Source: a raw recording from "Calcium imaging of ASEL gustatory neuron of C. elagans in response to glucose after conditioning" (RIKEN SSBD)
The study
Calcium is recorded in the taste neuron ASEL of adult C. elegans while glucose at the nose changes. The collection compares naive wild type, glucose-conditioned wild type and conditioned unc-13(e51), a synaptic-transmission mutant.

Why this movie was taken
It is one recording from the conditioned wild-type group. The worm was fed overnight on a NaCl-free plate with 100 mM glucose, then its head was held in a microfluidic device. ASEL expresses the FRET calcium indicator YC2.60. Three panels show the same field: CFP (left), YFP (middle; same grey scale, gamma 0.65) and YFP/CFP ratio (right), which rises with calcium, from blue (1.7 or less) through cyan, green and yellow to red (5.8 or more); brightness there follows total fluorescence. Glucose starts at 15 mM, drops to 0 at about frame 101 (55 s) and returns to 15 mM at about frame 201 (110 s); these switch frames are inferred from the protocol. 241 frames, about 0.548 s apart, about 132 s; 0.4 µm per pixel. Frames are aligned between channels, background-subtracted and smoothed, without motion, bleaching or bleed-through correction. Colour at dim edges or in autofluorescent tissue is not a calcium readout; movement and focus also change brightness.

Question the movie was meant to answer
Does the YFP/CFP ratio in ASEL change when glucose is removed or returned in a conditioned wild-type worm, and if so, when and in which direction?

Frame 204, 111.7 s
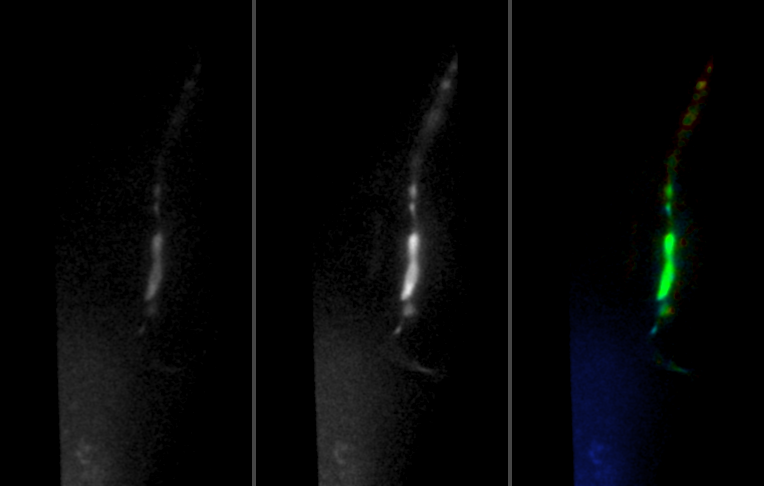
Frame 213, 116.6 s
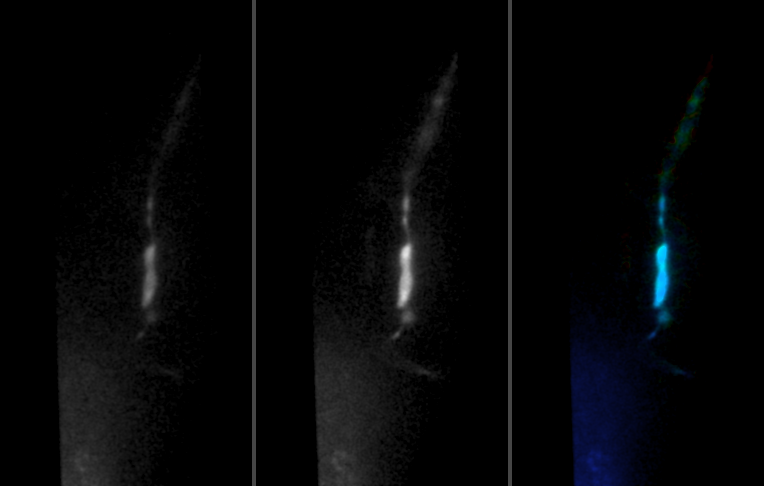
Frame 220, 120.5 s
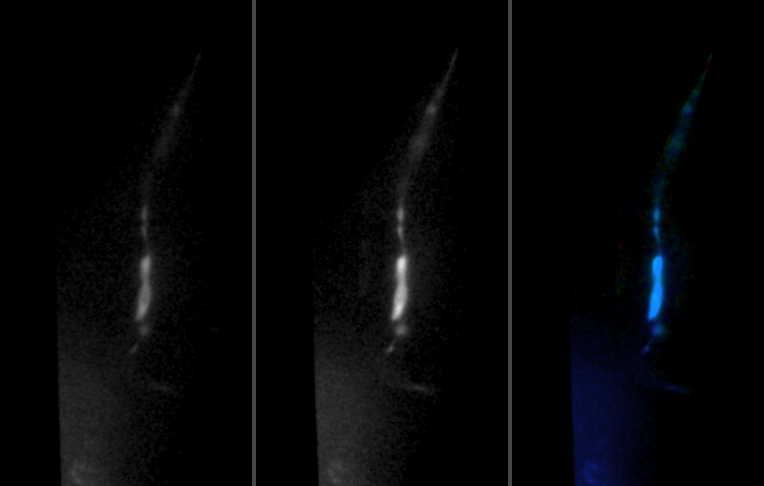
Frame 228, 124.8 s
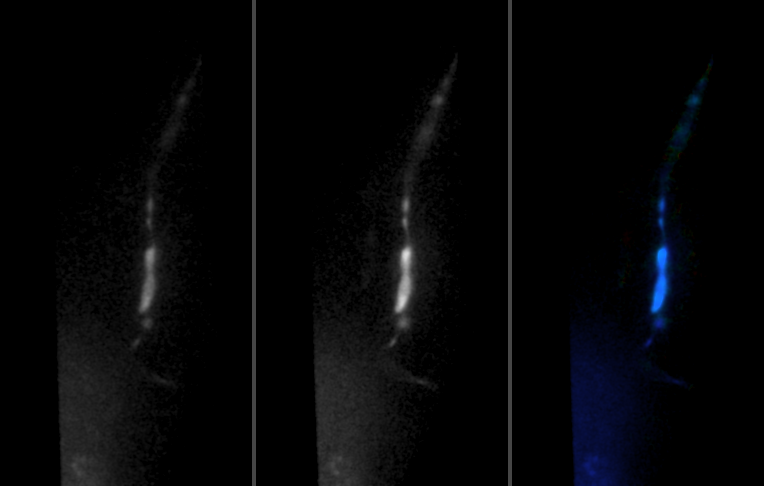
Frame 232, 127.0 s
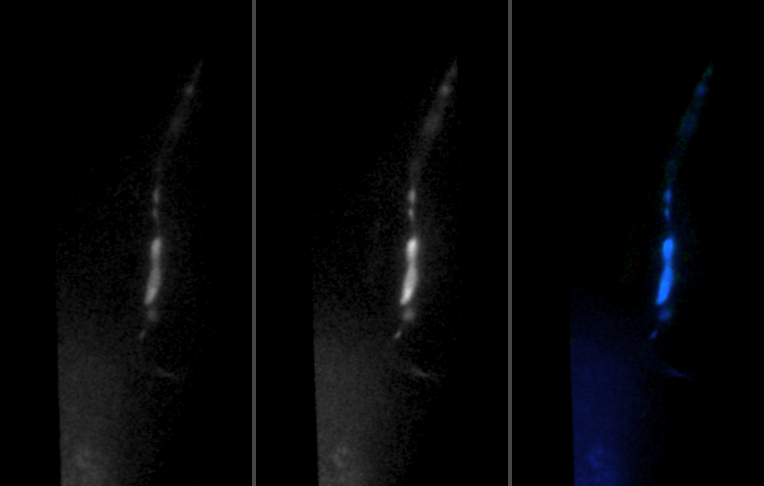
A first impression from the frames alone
ASEL ends far below its starting calcium level in nominally the same glucose. Frames: the ratio was about 2.65-3.85 in the first 15 mM period but settles near 2.0 in the second, with no recovery in 22 s. CFP brightens early in the fall, which argues against bleaching alone. The pre-removal downward drift is much too slow to explain it. Inference: ASEL calcium may encode recent concentration change, with 15 mM acting as inhibitory after a glucose-free minute. Alternatively, the first 15 mM period was not a true resting state because of how the worm was loaded.

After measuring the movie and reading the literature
Returning glucose leaves ASEL quieter than at start
When glucose came back after a glucose-free minute, this worm's left taste neuron fell to a calcium signal about a third lower than at the start in the same glucose, most likely because a neuron that was restlessly active at the start went quiet, although the recordings cannot show what caused it.

This worm spent a minute in 15 mM glucose, about a minute without it, and then got it back. ASEL, which is activated by glucose removal, did not return to where it began. Its ratio was 3.35 in the authors' 5-15 s baseline, never went below about 2.7 before removal, and averaged 2.11 at the end, still falling slightly. Soma, dendrite and rear body agree, CFP rises as YFP falls, and the colour of the ratio panel gives the same answer. A background error would have to equal 26% of the final CFP; the gut moves the other way. ROI choice or averaging did not produce it.

The cause is untested: there is no constant-glucose control, voltage or longer recording.

Drift is a stronger rival than the first reader allowed. Continued in a straight line it covers most of the gap in this movie, and brighter CFP does not exclude acceptor bleaching. The replicates weaken it: conditioned worm 10 is flat before removal, ends at 0.62 of baseline, then climbs from 1.98 to 2.68 in its last three frames. Bleaching does not reverse like that. That is one worm.

All 7 of 7 worms end below their own first-15-mM mean, and 6 of 7 below their lowest earlier 20-frame window. But in four of those six the margin is only 3-6%, small enough for slight bleaching or a background offset. A deep gap, 28-35%, is seen in 2 of 7, both conditioned wild type (2 of 4); 0 of 2 naive and 0 of 1 unc-13 worms show it. These numbers cannot say whether conditioning matters.

My preferred reading, at about 55%, is that the beginning is not rest. Some traces start high and decay, others fluctuate; in 5 of 7 a trough came within 10% of the final level, or below it, before removal. Returning glucose would then switch ongoing activity off. Against this, main and worm 10 never approached their final level earlier, the final stretch is not always quieter than the quietest earlier one, and in main the final fall is faster than earlier falls. For those two worms, a dependence on recent glucose history remains open.

The nearest paper is the source, PMC10503759, which reports that ASEL calcium drops rapidly when glucose rises and plots the mean trace in Fig 2C; that figure, which I could not see, may contain the undershoot, and the passages read do not discuss it. AWC and ASK are known to be active at rest and inhibited by stimuli. What is left as new is the comparison of the two 15 mM periods, worm by worm, which is modest.

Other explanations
1. History-dependent or below-rest inhibition (the reader's reading): about 15%. Seen, for: the deep gap in 2 of 7 movies. Against: it is absent in 5 of 7; no dose, interval or voltage data.
2. First 15 mM not a resting state because of loading, light onset or carry-over: overlaps with the best explanation; about 15% as sole cause. For: decaying starts in 3 of 7. Against: WT_10 is flat for 100 frames (slope 0.0003) yet ends at 0.62 of R0. Carry-over of plate glucose alone is unlikely because naive_5, raised without glucose, also starts high.
3. Drift or acceptor bleaching: about 10%. For: in main the drift line covers most of the gap; WT_7 and unc-13_12 also drift down; the unc-13_12 total signal falls (1.21 to 0.79), though its head moves and bodies overlap; the small 3-6% gaps in four movies are within what slow bleaching could give. Against: WT_10, WT_1 and naive_13 have flat or rising lines yet end low; main's Y+kC total does not fall (0.93, 0.98, 0.99); WT_1's early floor (1.40) was lower than its late one (1.54); WT_10 recovers within 1-2 s. Brighter CFP, the reader's argument, does not exclude acceptor bleaching.
4. Second solution different: about 3%, untestable here.
5. Motion, focus, background: about 2% for main; offsets of only 3-7% of CFP would erase the small gaps in four other movies, so those small gaps should not be relied on.

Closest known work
Nearest, opened: PMC10503759 (source paper). Same: ASEL falls rapidly on glucose return. Left over: explicit comparison of second with first 15 mM, and the single-worm variability of the start.
PMC6894930 (opened, passages): states that AWC and ASK are active at rest and inhibited by stimulus addition. Same principle; other neurons and cues.
PMC3426523 (opened, passages): AWC model in which calcium decreases on odour addition, also when odour is re-added during high post-removal calcium. Same sequence, odour instead of glucose.
PMC8429449 (opened, passages): model in which ASER hyperpolarises and ASEL depolarises to NaCl increases. Opposite sign for ASEL, salt not sugar.
PMC9142520 (opened, keyword search without match): not informative.
PMC6401061 (not opened, abstract only): all-or-none ASEL depolarisation to NaCl.

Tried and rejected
Withdrawn after checking: that the deep undershoot is independent of training and UNC-13 (it appears only in conditioned wild type, 2 of 7 worms); that return falls are no faster than earlier falls (true by raw slope in WT_10, WT_7 and unc-13_12 against 0 mM falls, false in main; mixed in relative rate); that WT_10 was quiet for 17-20 s (about 12 s near its floor). 
Drift extrapolation: covers most of main's gap, fails in WT_10, WT_1 and naive_13; linear extrapolation is meaningless in naive_5 and WT_7 (it runs to 0.1-0.7). 
Naive_13: weak return response, poor fit; it had already declined to 1.91 before return. It counts for level only. 
First ROI changed area in main when bodies merged; repeated with fixed pixel count, fixed bands and ratio-panel colour, with agreement. 
Gut ratio as null: rises 3-21% in all seven, never falls.

